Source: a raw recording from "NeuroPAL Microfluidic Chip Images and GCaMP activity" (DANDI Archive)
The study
Young adult C. elegans of a NeuroPAL strain, whose colour code identifies neurons in a separate still image, also express nuclear GCaMP6s in all neurons. Worms are imaged in a microfluidic chip during two odours and a salt, to study how activity across identified neurons represents chemical stimuli.

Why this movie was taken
It is one of many such recordings, not chosen for what it shows (worm 20190929_05, strain OH16230, semi-immobilized). Pulses of 10 s: 2-butanone 19.8 to 29.8 s, 160 mM NaCl 79.8 to 89.8 s, 2,3-pentanedione 139.8 to 149.8 s. One grey panel, no colour code: round spots are neuronal nuclei, brighter as calcium rises; fine specks behind the brain are probably autofluorescent gut granules. Spinning-disk confocal, 4 volumes/s, three averaged per frame (about 0.75 s), 240 frames, 0 to 179.2 s, excerpted from a longer recording. Maximum projection of 21 planes 1.5 µm apart, so nuclei can overlap; enlarged 2x. Pixels are given as 0.267 µm (unclear whether before or after enlargement). Fixed contrast, gamma 0.7; motion and bleaching uncorrected; the view may be rotated or mirrored.

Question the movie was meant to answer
Does calcium in any head neuron nuclei change around each chemical pulse, and if so where, when and in which direction?

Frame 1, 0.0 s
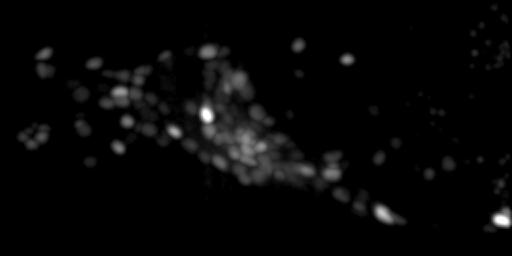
The worm's head neurons are in their unstimulated baseline, since butanone arrives only at 19.8 s. Each round spot is a neuron's nucleus, where GCaMP6s reports calcium that rises when the cell depolarises and lags the electrical event by a second or so. The gut-like granules place the tail-ward side behind the brain. The looser nuclei toward the nose are probably the anterior ganglion. The crowded mass behind them probably holds the lateral and ventral ganglia around the nerve ring, and the trailing file is probably the retrovesicular ganglion leading into the ventral cord.

In other work, ciliated sensory neurons such as AWA, AWC and ASE, whose endings reach the nose, detect odours and salt. Some are excited by a stimulus, while others are silenced and fire on its removal. They drive interneurons, then command and motor neurons. The three pulses test which cells join each response, against spontaneous activity that also fluctuates.

Calcium signal is already uneven: one nucleus within the head ganglia and a few along the ventral file far outshine dim neighbours. One frame cannot separate ongoing activity from stronger reporter expression or overlapping nuclei, so only change over time will reveal activity, and identities remain open without the colour code.

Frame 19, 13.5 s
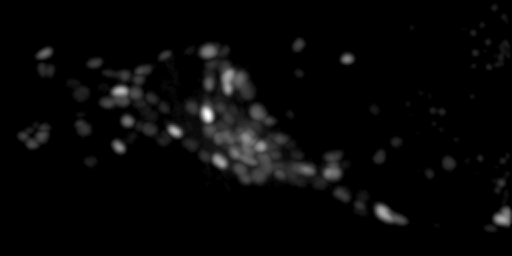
The brain is changing state without any stimulus, since butanone is still 6 s away. Calcium climbs in what looks like two adjoining nuclei in the dorsal part of the ganglia behind the ring: they begin to brighten by about 4.5 to 5 s, rise fastest between 6.7 and 9.7 s, then hold high. A dimmer nucleus just noseward rises with them, and one on the ventral edge of the ganglia brightens more gradually, roughly doubling. In the opposite direction, the very bright nucleus in the ventral file at the edge of the view starts to drop by 9 s and has lost half its signal by 13.5 s. The head barely moves, so this is loss of calcium and not a cell leaving the field. The brightest nucleus of the ganglia begins to follow it down from about 12 s.

Cells rising and holding together suggests shared synaptic or gap-junction drive. In other immobilised worms, command and motor neurons such as AVA and RME switch between opposing groups linked to backward and forward movement [PMC13661047]. This may be such a switch, but without identities that is a guess. Many other nuclei are steady, so the change is selective. Later responses must be judged against this moving baseline.

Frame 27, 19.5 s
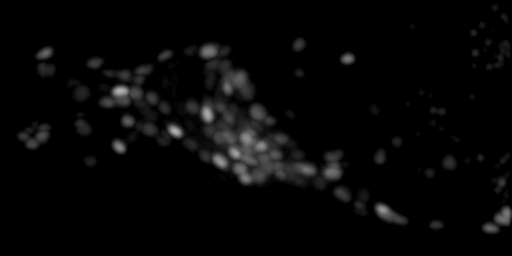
The brain leaves the state it entered earlier, and does so just before butanone arrives at 19.8 s, so this switch is spontaneous. Calcium falls in the previously active dorsal group. The dimmer noseward nucleus fades clearly by 15.7 s, and the adjoining pair falls more slowly to near-baseline by 18.7 to 19.5 s. The brightest nucleus of the ganglia, already slipping since about 12 s, drops out of display saturation at 14.2 s and falls to about half its starting level by 19.5 s. The bright elongated neuron of the ventral file and the cell at the edge of view fall with it. The ventral-edge nucleus that had risen with the dorsal group dims late.

As they fall, other neurons rise: several nuclei in the ventral part of the ganglia brighten gradually, and two cells in the ventral file light up in turn, the tail-ward one by 15.7 s and the one ahead of it by about 18 to 18.7 s. These are probably motor neurons, so the file itself splits into falling and rising members.

Opposite changes in stationary nuclei argue against bleaching or a focus shift and strengthen the idea of competing groups, perhaps forward and reverse motor programs. Cells still changing now could be mistaken for odour responses.

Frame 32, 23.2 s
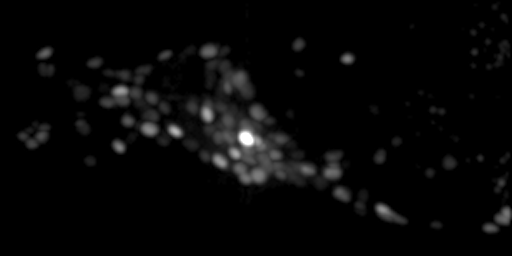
A strong, selective calcium response follows butanone onset at 19.8 s. One nucleus in the middle of the ganglia behind the ring is little changed to 21.0 s, rises by 21.7 s and saturates the display by 22.5 to 23.2 s, hiding its true peak. This is probably an odour-excited sensory neuron such as AWA, which attractive odours activate in other work [PMC6894930], though the colour code would be needed to identify it. Fluid delivery, calcium entry into the nucleus and indicator kinetics could all contribute to the delay of under 2 s.

The nucleus just dorsal of it responds too, but briefly: it doubles by 22.5 s and already fades at 23.2 s while its neighbour is still clipped, so glare alone cannot explain it. A neuron on the ventral side of the anterior group and one at the ventral edge of the ganglia rise from about 21.7 to 22.5 s; these may be downstream cells. A nucleus between the odour cell and the brightest cell only flickers at 20.2 to 21.0 s. The nucleus just tail-ward of the odour cell instead fades from about 21.7 s despite its neighbour's glare, which suggests genuine suppression. AWC, one of which senses butanone [PMC2213652], is silenced by odour in other work.

The weaker changes could still belong to the spontaneous switch. The abrupt, much larger response is the best candidate for odour drive, but one pulse cannot prove it.

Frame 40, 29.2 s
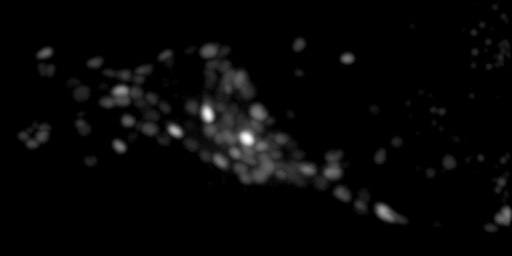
The butanone response is subsiding while the odour is still on: the strongly activated mid-ganglion neuron peaks around 23 to 24 s, then its saturated core shrinks steadily to 29.2 s, though it remains very bright. The pulse ends only at 29.8 s, so odour removal cannot explain this. Sensory adaptation, or calcium channels closing while pumps clear calcium, probably can.

The ventral neuron of the anterior group loses its calcium faster, dimming clearly by 27 s and nearing its neighbours by 28.5 s, and cells at the ventral edge of the ganglia fade too. Their rise and fall alongside the odour cell fits downstream drive but does not prove it.

Meanwhile, the elongated nucleus just noseward and dorsal of the odour cell brightens sharply between 27 and 29.2 s, and a dim neighbour beneath it follows. In the ventral file, two tail-ward cells fade as one ahead brightens. This opposed pattern suggests another network switch, already under way before odour offset, so it is not an off response.

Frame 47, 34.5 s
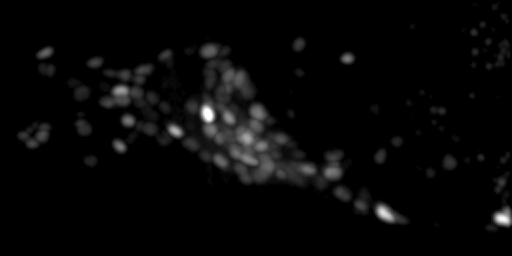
Butanone ends at 29.8 s, and the odour-excited neuron quickly loses its calcium: it is still very bright at 30.0 s, clearly weaker by 30.7 to 31.5 s, and only modestly above its neighbours by 34.5 s. Loss of odour drive probably finishes what adaptation began, although earlier display saturation makes the two rates hard to compare.

Other neurons now switch on. A nucleus between the odour cell and the bright elongated cell emerges by 30.7 s and plateaus from about 33 s, at roughly three times its level during the odour, while a long nucleus on the ventral side of the odour cell rises in parallel. The cell suppressed during butanone, just tail-ward of the odour cell, also brightens modestly despite less glare from its neighbour. These are candidate off responses, such as AWC shows in other work, or cells downstream of one.

The elongated cell keeps climbing into saturation, continuing its pre-offset rise. In the ventral file, the bright motor-like neuron brightens with it, and the cell at the edge of view climbs steadily from 30 s, more than doubling by 34.5 s. A concurrent network switch could therefore explain some of the rises.

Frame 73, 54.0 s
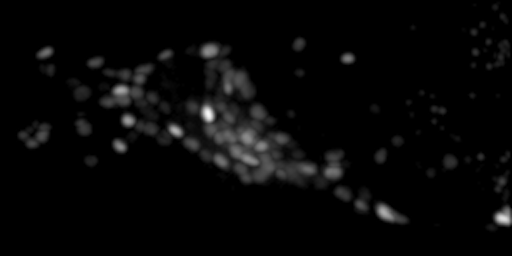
The network keeps switching with no chemical present, so its spontaneous cycle has outlasted the butanone response. One dorsal nucleus, probably part of the group active before the pulse, gains calcium from about 37.5 s and peaks at 43.5 to 44.2 s; the dimmer nucleus noseward of it flickers at 37.5 to 38 s and peaks with it at 44.2 s. Both are back near baseline by 47.2 to 48 s. Their repeated pairing strengthens the idea of shared drive.

The candidate off cell between the odour cell and the elongated cell dips near 37 s, peaks again at about 44 s and dims by 47.2 s with the dorsal cells. It may therefore depend partly on network state, so odour removal need not be its only drive.

During this dorsal burst the ventral-file cell at the edge of view loses nearly 40% of its signal and the elongated cell about 15%. Both recover by 50 to 51 s, after the dorsal cells have fallen, then decline again. Bleaching cannot recover, so these dips are neural and suggest brief inhibition or withdrawn drive. Mid-ganglion cells flash at about 51 to 52 s. The long ventral nucleus stays active, while the odour cell remains modest, without another butanone-sized burst.

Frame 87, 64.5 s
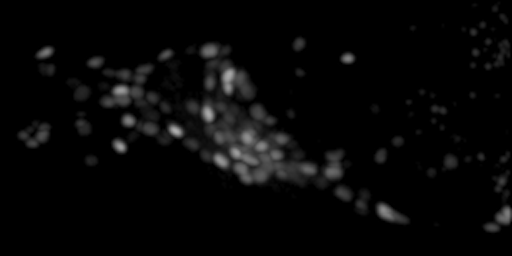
The network makes another spontaneous switch, with no stimulus present and salt still 15 s away. Up to 60.7 s the elongated cell and the ventral-file cell at the edge of view fade gradually, while a more noseward ventral-edge neuron has been active since about 57 s. By 63.0 s calcium has jumped in the adjoining dorsal pair and in the dimmer nucleus just noseward of it, and it is higher still at 64.5 s. Nuclei on the ventral edge of the ganglia rise with them, as do small nuclei noseward and tail-ward of the long ventral one. A ventral-file cell near the edge of view lights up from about 63 s. This resembles the cells that switched on before butanone, so their return without odour supports recurring internal states built on shared synaptic or gap-junction drive.

Other neurons move the opposite way. The elongated cell loses calcium faster after 60.7 s, and the more noseward ventral-edge neuron, the bright motor-like neuron in the ventral file and one anterior-group neuron also dim. This opposition suggests reciprocal inhibition or loss of shared excitation, perhaps a change of motor program. Bleaching could contribute to the slow fade but not to this sudden, selective switch, which will set the baseline for salt.

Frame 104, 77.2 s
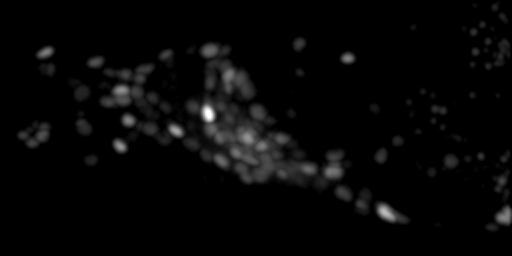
The network leaves the dorsal-group state and enters another, still before salt arrives at 79.8 s. The adjoining dorsal pair loses calcium from about 66 s and is near baseline by 70.5 to 72.7 s. The ventral-edge nuclei and the ventral-file cell near the edge of view, which had risen with it, dim from about 67 to 69 s.

The elongated cell reverses its decline: it is lowest at about 67 to 68 s, turns up from about 70 s, climbs fastest between 71 and 75 s and is saturated from 75 s. The dim neighbour beneath it follows. In the ventral file, the bright motor-like neuron rises alongside it, about doubling, as the tail-ward cell dims. The same combination appeared at 27 to 29 s during butanone, so its return without odour supports the earlier reading of a spontaneous switch, probably through recurrent circuit drive.

One cell of the dorsal pair and the dimmer nucleus noseward of it climb again from about 75 s while the elongated cell is high, but the pair's other cell stays at baseline. The pair therefore need not act as one unit, and it is not strictly opposed to the elongated cell. All of these are already changing before salt and make poor evidence for a salt response.

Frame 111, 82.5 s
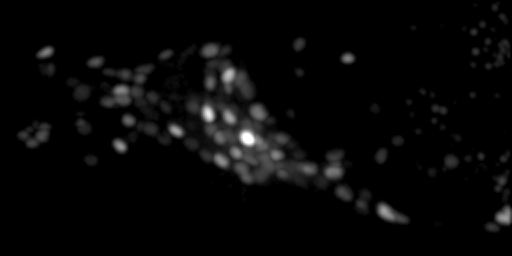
A strong, selective calcium response follows salt onset at 79.8 s. A mid-ganglion neuron is little changed at 81.0 s, rises by 81.7 s and saturates the display by 82.5 s. It lies where the butanone cell did, to within a small fraction of a nucleus, and has a similar delay, so the earlier AWA suggestion is less secure. One broadly responsive neuron, overlapping odour and salt cells, or sensitivity to the fluid switch itself could explain this. ASEL, for example, is excited by rising salt in other work [PMC6333676], and left and right partners overlie each other in this projection. Unlike during butanone, the nucleus just dorsal of the responder shows no separate burst.

The nucleus between the responder and the elongated cell, the candidate off cell after butanone, more than triples between 80.2 and 82.5 s, so removal of a stimulus cannot be its only drive. A large round dorsal nucleus doubles and a nucleus near the tail-ward side of the ganglia also brightens, making them candidate sensory or downstream cells, although the latter had risen spontaneously at about 64 s. The nucleus just tail-ward of the main responder dims slightly, again suggesting suppression. Unlike during butanone, the anterior group shows no clear rise.

The elongated cell loses calcium by 82.5 s, possibly through inhibition or a state change. One dorsal nucleus was already climbing before salt, so its rise is probably partly spontaneous.

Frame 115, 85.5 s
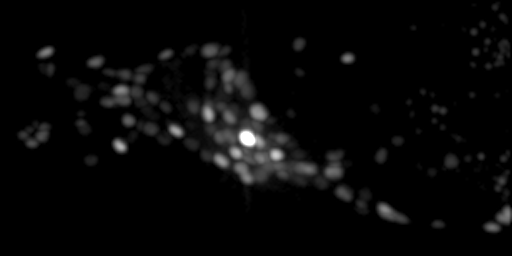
Salt, still present, is sustaining its main response: the mid-ganglion neuron's saturated core widens until about 84 s, then holds to 85.5 s. With butanone, the core was already shrinking at this delay, so salt probably drives this cell more strongly or adapts it more slowly, though clipping hides the true peak.

The large round dorsal nucleus climbs alongside it to about 85.5 s, nearly three times its level before salt. It was flat in the seconds before the pulse, which makes it a good candidate salt-driven cell. The nucleus near the tail-ward side of the ganglia climbs even more, to about 84.7 to 85.5 s, but several ventral ganglion nuclei and two tail-ward ventral-file cells rise with it, the same company it kept in earlier spontaneous switches. The candidate off cell peaks at 83.2 s and then fades, so its salt response was brief. The far flank of the nucleus just tail-ward of the responder keeps dimming, so the spot beside the responder is probably glare over a suppressed cell.

Meanwhile, one dorsal nucleus and the elongated cell lose calcium together, and the motor-like neuron dims. Salt may have triggered this state change or merely coincided with it. A neuron at the ventral edge of the anterior group also starts to brighten from about 83 s.

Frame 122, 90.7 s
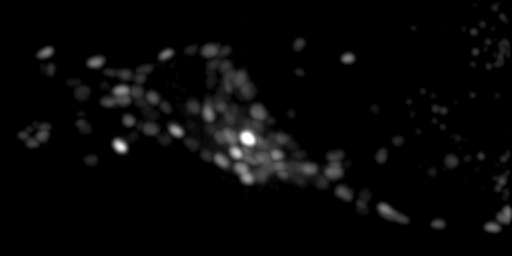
The main salt-driven neuron holds high calcium through the pulse, but its saturated core starts to narrow at about 87.7 s with salt still present, shrinks by about a quarter to 90.0 s, then collapses after salt ends at 89.8 s. Modest adaptation followed by loss of stimulus drive fits this, and the decline is much later than during butanone.

The candidate partner near the tail-ward side of the ganglia declines from about 86 s, quickly after 90 s. The large round dorsal nucleus fades too, as does the elongated cell. A group of ventral ganglion nuclei instead keeps gaining calcium to a peak near 89 to 90 s, with two tail-ward ventral-file cells, so the ventral group that rose in earlier spontaneous switches is now strongly active.

In the anterior group, a neuron at the ventral edge brightens progressively from about 83 s and has doubled by 90.7 s. It is not the neuron that answered butanone, which lies tail-ward and dorsal of it and changes little during salt. A dorsal neuron near the nose rises over the same seconds. These slow rises could be late salt responses or follow network state. Just noseward of the main responder a mid-ganglion nucleus brightens at 90.7 s, but the same spot has flickered repeatedly without any stimulus, so it is poor evidence for an off response.

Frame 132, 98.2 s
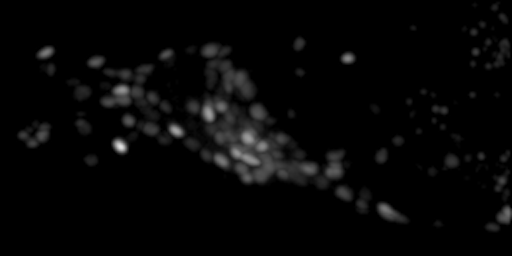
Salt ended at 89.8 s, and the main responder now loses its calcium. It drops out of saturation by 92.2 s, falls most by 94.5 s, then declines slowly to only modestly above its neighbours. This fits closing channels plus pumping, blurred by indicator kinetics.

Other cells switch on with the loss of salt. The long ventral nucleus climbs from about 92 s to 98.2 s, nearly doubling, as it did after butanone. The nucleus just tail-ward of the responder, suppressed through both pulses, emerges by 94.5 to 96 s as the nearby glare shrinks. Their repetition strengthens the case for off responses or rebound from inhibition. A nucleus touching the elongated cell's dorsal, tail-ward side also brightens from 91.5 s and climbs to about 97.5 s. It is a different cell from the one that answered salt onset between the responder and the elongated cell, and it was steady after butanone, so it is a candidate salt-off cell. The ventral-edge anterior neuron peaks at about 91.5 s and stays high.

The active ventral ganglion nuclei and two tail-ward ventral-file cells dim, the motor-like cell ahead brightens slightly, and the elongated cell rises from about 96 s. This familiar combination suggests that a network switch overlaps the salt offset.

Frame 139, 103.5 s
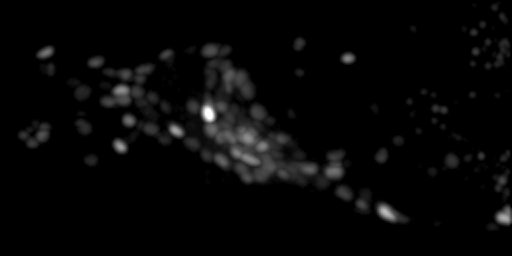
The network completes the switch that was starting at 98.2 s, more than 8 s after salt ended. The elongated cell gains calcium steadily, saturating the display by about 100.5 to 102 s and then holding. The dim neighbour beneath it follows, and the motor-like neuron in the ventral file brightens, most clearly from 102 s, along with the cell at the edge of view. This combination has now appeared during butanone, with no stimulus and after salt, so it is probably a recurrent internal state with shared drive, although salt removal could have influenced its timing.

Other cells lose calcium. The anterior group's ventral-edge neuron, which had brightened during salt, fades progressively, ending its late rise. The candidate salt-off nucleus against the elongated cell's tail-ward side dims despite growing glare beside it, so its post-salt activity was limited to several seconds and may depend on network state. The main salt responder is back near its level before the pulse, while the long ventral nucleus stays active.

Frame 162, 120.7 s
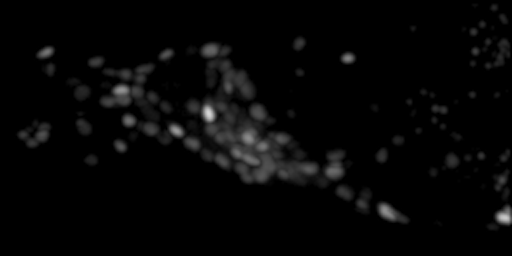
With no chemical present, the network slowly leaves its elongated-cell state, interrupted by a brief spontaneous burst. A dorsal nucleus gains calcium by 106.5 s and is brightest at about 109.5 s, when the dimmer nucleus noseward of it lights up too. A mid-ganglion cell beside the elongated cell's dim ventral neighbour brightens at the same moment; it also rose with the dorsal cells at about 44 s. All three are nearly back down by 112.5 to 114.7 s. The dorsal pairing repeats the 44.2 s event, again with the elongated cell high, so shared drive is likely but strict opposition between these cells is not.

The elongated cell stays close to saturation to about 112.5 s, then loses calcium progressively to 120.7 s, about a third below its peak, and its dim neighbour follows. The ventral-file cell at the edge of view saturates by 106.5 s and fades late, while the motor-like neuron also declines. Bleaching may contribute, but a noseward ventral-edge neuron gains calcium from about 112.5 to 119 s, which favours a gradual redistribution of activity. The salt-linked neuron at the anterior group's ventral edge keeps fading, and the main stimulus responder stays modest, leaving a quieter baseline for pentanedione.

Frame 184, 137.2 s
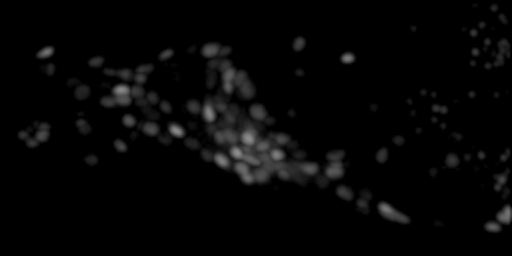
The network runs through another spontaneous cycle before pentanedione arrives at 139.8 s. One cell of the dorsal pair and the dimmer nucleus just noseward gain calcium gradually from about 125 s and peak near 133 to 134 s. The elongated cell, having declined to 122 s, holds a plateau while they rise and falls only from about 132 s; by 137.2 s both dorsal cells have dropped sharply as well. These cells therefore part company and rejoin, which again argues against strict opposition between them.

As they fall, other neurons take over. The nucleus just noseward of the long ventral cell and a small one tail-ward of it rise by 134.2 s and more by 137.2 s, along with ventral-edge cells. In the ventral file, the motor-like neuron and the cell at the edge of view dim as a cell near the edge brightens. The nucleus just tail-ward of the main responder, suppressed during the earlier pulses, fades too, now with no stimulus.

A similar sequence preceded butanone, so this is probably a recurring handover between circuit states, perhaps motor programs. Cells already changing now, in either direction, are poor evidence for any pentanedione response.

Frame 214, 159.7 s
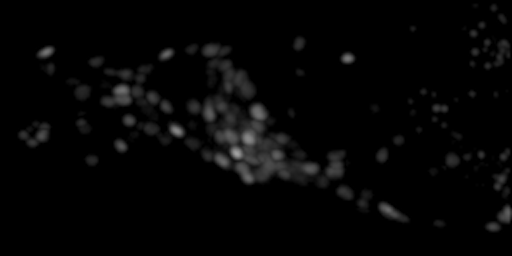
Pentanedione, present from 139.8 to 149.8 s, excites a different nucleus from butanone and salt. The nucleus just dorsal of the earlier main responder is unchanged at 141.0 s, rises almost fourfold by 141.7 s, peaks at 142.5 s, falls by nearly half by 148.5 s with the odour still on, and is almost back down by 152.2 s. This neuron burst briefly with butanone too, so it is probably an adapting odour sensory cell. A small nucleus ventral of the column flashes with it until about 146 s. The main responder itself barely changes, which argues that its earlier responses were not caused by fluid switching alone.

The butanone-linked ventral neuron of the anterior group triples by about 145.5 s and falls by 151.5 s, and the ventral-edge ganglion nucleus that also answered butanone follows. Neither answered salt, so both are good candidates for odour-linked, probably downstream, cells. The nucleus just tail-ward of the main responder was already fading from about 133 s, drops a little further at 142.5 s and does not recover after the pulse. Network state explains that at least as well as odour suppression.

After odour removal, a large round dorsal nucleus gains calcium by 152.2 s, peaks near 157 s and remains raised: a candidate off response, although the same nucleus rose at salt onset. The nucleus noseward of the long ventral cell was rising before the pulse and stays high, so it remains poor evidence for an odour response.

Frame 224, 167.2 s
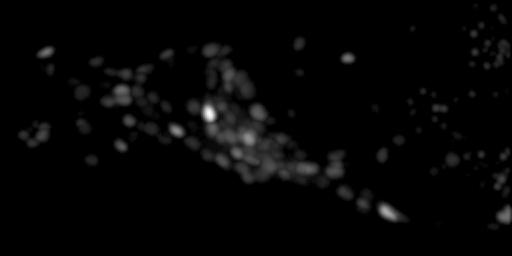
The network re-enters its elongated-cell state for a fourth time, starting about 12 to 13 s after pentanedione ended. The elongated cell is nearly steady to 162 s, doubles by 163.5 s and nears display saturation by 167.2 s. The dim neighbour beneath it follows by 165 s, as does the motor-like neuron in the ventral file. The same group rose during butanone, with no chemical present and about 8 s after salt ended. This varying delay favours an internally generated state with shared synaptic or gap-junction drive, although a stimulus could still shift its timing.

The opposing group switches off first: the small tail-ward nucleus and the nucleus just noseward of the long ventral cell have been falling since about 158 s and are well down by 161 to 162 s, with ventral-edge cells and a ventral-file cell near the edge of view. Loss of their activity could release the elongated group from inhibition, but order alone cannot prove this.

The large round dorsal nucleus, a candidate pentanedione off cell, has lost part of its calcium by 162 s and then changes little, so it outlasts the ventral group.

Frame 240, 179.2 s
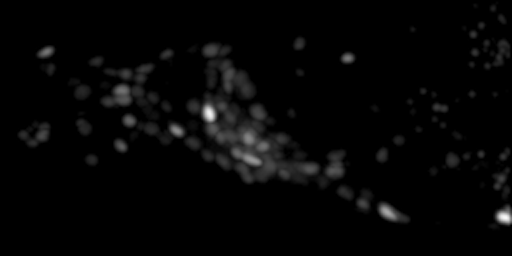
With no chemical present, the network settles into its elongated-cell state and recruits more neurons. The elongated cell peaks near 169 s and then stays high, sagging slightly, and the motor-like neuron stays bright. The ventral-file cell at the edge of view climbs throughout, from 167 s, and is close to its plateau by 175 to 178 s. That cell also lagged the elongated cell after salt, suggesting slower or downstream drive; the head is still here, so movement across the edge does not explain the climb.

The nucleus just tail-ward of the main responder emerges by 173.2 s and holds from 175.5 s, about double its earlier level, while the long ventral nucleus climbs through 179.2 s. Both were candidate off cells, but here they rise more than 20 s after pentanedione ended, so the earlier off-response reading now looks less secure: network state probably drives them at least partly. Glare cannot explain this, because the main responder stays modest.

The large round dorsal nucleus loses calcium mostly between 171 and 175.5 s, ending its raised activity after the odour, and a ventral-edge cell fades too. Selective, opposite changes argue against bleaching alone.

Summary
Head sensory neurons pass chemical signals to interneurons and motor neurons that also generate activity of their own. Nuclear GCaMP6s showed both here. After butanone (19.8 s), a mid-ganglion neuron gained calcium by 21.7 s, saturated by 22.5 to 23.2 s, and declined before the odour ended. After salt (79.8 s), a neuron at the same site rose by 81.7 s and stayed clipped until about 91.5 s, narrowing only slightly during the pulse. Pentanedione (139.8 s) left that site almost unchanged and instead excited the nucleus just dorsal of it, which rose by 141.7 s, peaked at 142.5 s, adapted, and was nearly down by 152 s.

Between and during pulses the network kept switching. A dorsal group was active at about 7 to 15, 44, 63 to 66, 78 to 83, 109 and 134 s. The elongated cell, already bright at 0 s, surged at 27 to 34, 70 to 77, 96 to 103 and 162 to 168 s, rising and falling almost exactly with a motor-like ventral-file neuron (correlation 0.97). A group of ventral ganglion and tail-ward ventral-file nuclei did the opposite. Shared synaptic or gap-junction drive probably links each group. Most resolvable nuclei fluctuated clearly over the three minutes, and a minority showed only slow dimming that bleaching could explain.

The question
Yes, but the movie answers only partly. The clearest changes are increases at the mid-ganglion site soon after butanone (21.7 to 23.2 s) and salt (81.7 to 82.5 s), and in the nucleus just dorsal of it soon after pentanedione (141.7 to 142.5 s); that nucleus also rose briefly with butanone. One ventral neuron of the anterior group and one nucleus at the ventral edge of the ganglia rose during both odours and not during salt. A different neuron, at the ventral edge of the anterior group, rose slowly during salt from about 83 s. At salt onset, a large round dorsal nucleus and the nucleus between the responder and the elongated cell also rose. The nucleus just tail-ward of the main responder dimmed during butanone and salt; before pentanedione it was already falling. Candidate off responses appeared at 30.7 to 34.5, 91.5 to 98 and 152 to 157 s. Those are less secure, because spontaneous switches overlapped them. One pulse per chemical, clipping, projection overlap and missing identities prevent assigning neurons or proving chemical specificity.

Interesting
1. Butanone and salt activated the same site, but butanone's response faded during the pulse whereas salt's lasted. This could be one broadly tuned neuron with different adaptation, or overlapping cells such as left and right partners. The shared location is fairly certain, the explanation is not. A pure flow response is unlikely, because the pentanedione switch left the site almost unchanged. Unclipped single planes, NeuroPAL identities and buffer-only switches would separate these.

2. The elongated cell and motor-like neuron repeatedly rose together, at varying delays from stimuli, while the ventral group fell. They may belong to one internal motor state, as opposed AVA and RME activity does in other restrained worms [PMC13661047]. I am confident of the recurrence, but not of its function. Long stimulus-free recordings, identification and silencing of candidate command neurons would test this.

3. The long ventral nucleus and the cell tail-ward of the responder rose after butanone and salt, but also at 173 to 179 s, over 20 s after pentanedione. Offset signals may be gated by, or confused with, network state. My confidence is moderate to low. Repeated pulses sorted by state, plus synaptic-release mutants such as *unc-13*, could distinguish sensory from circuit drive.

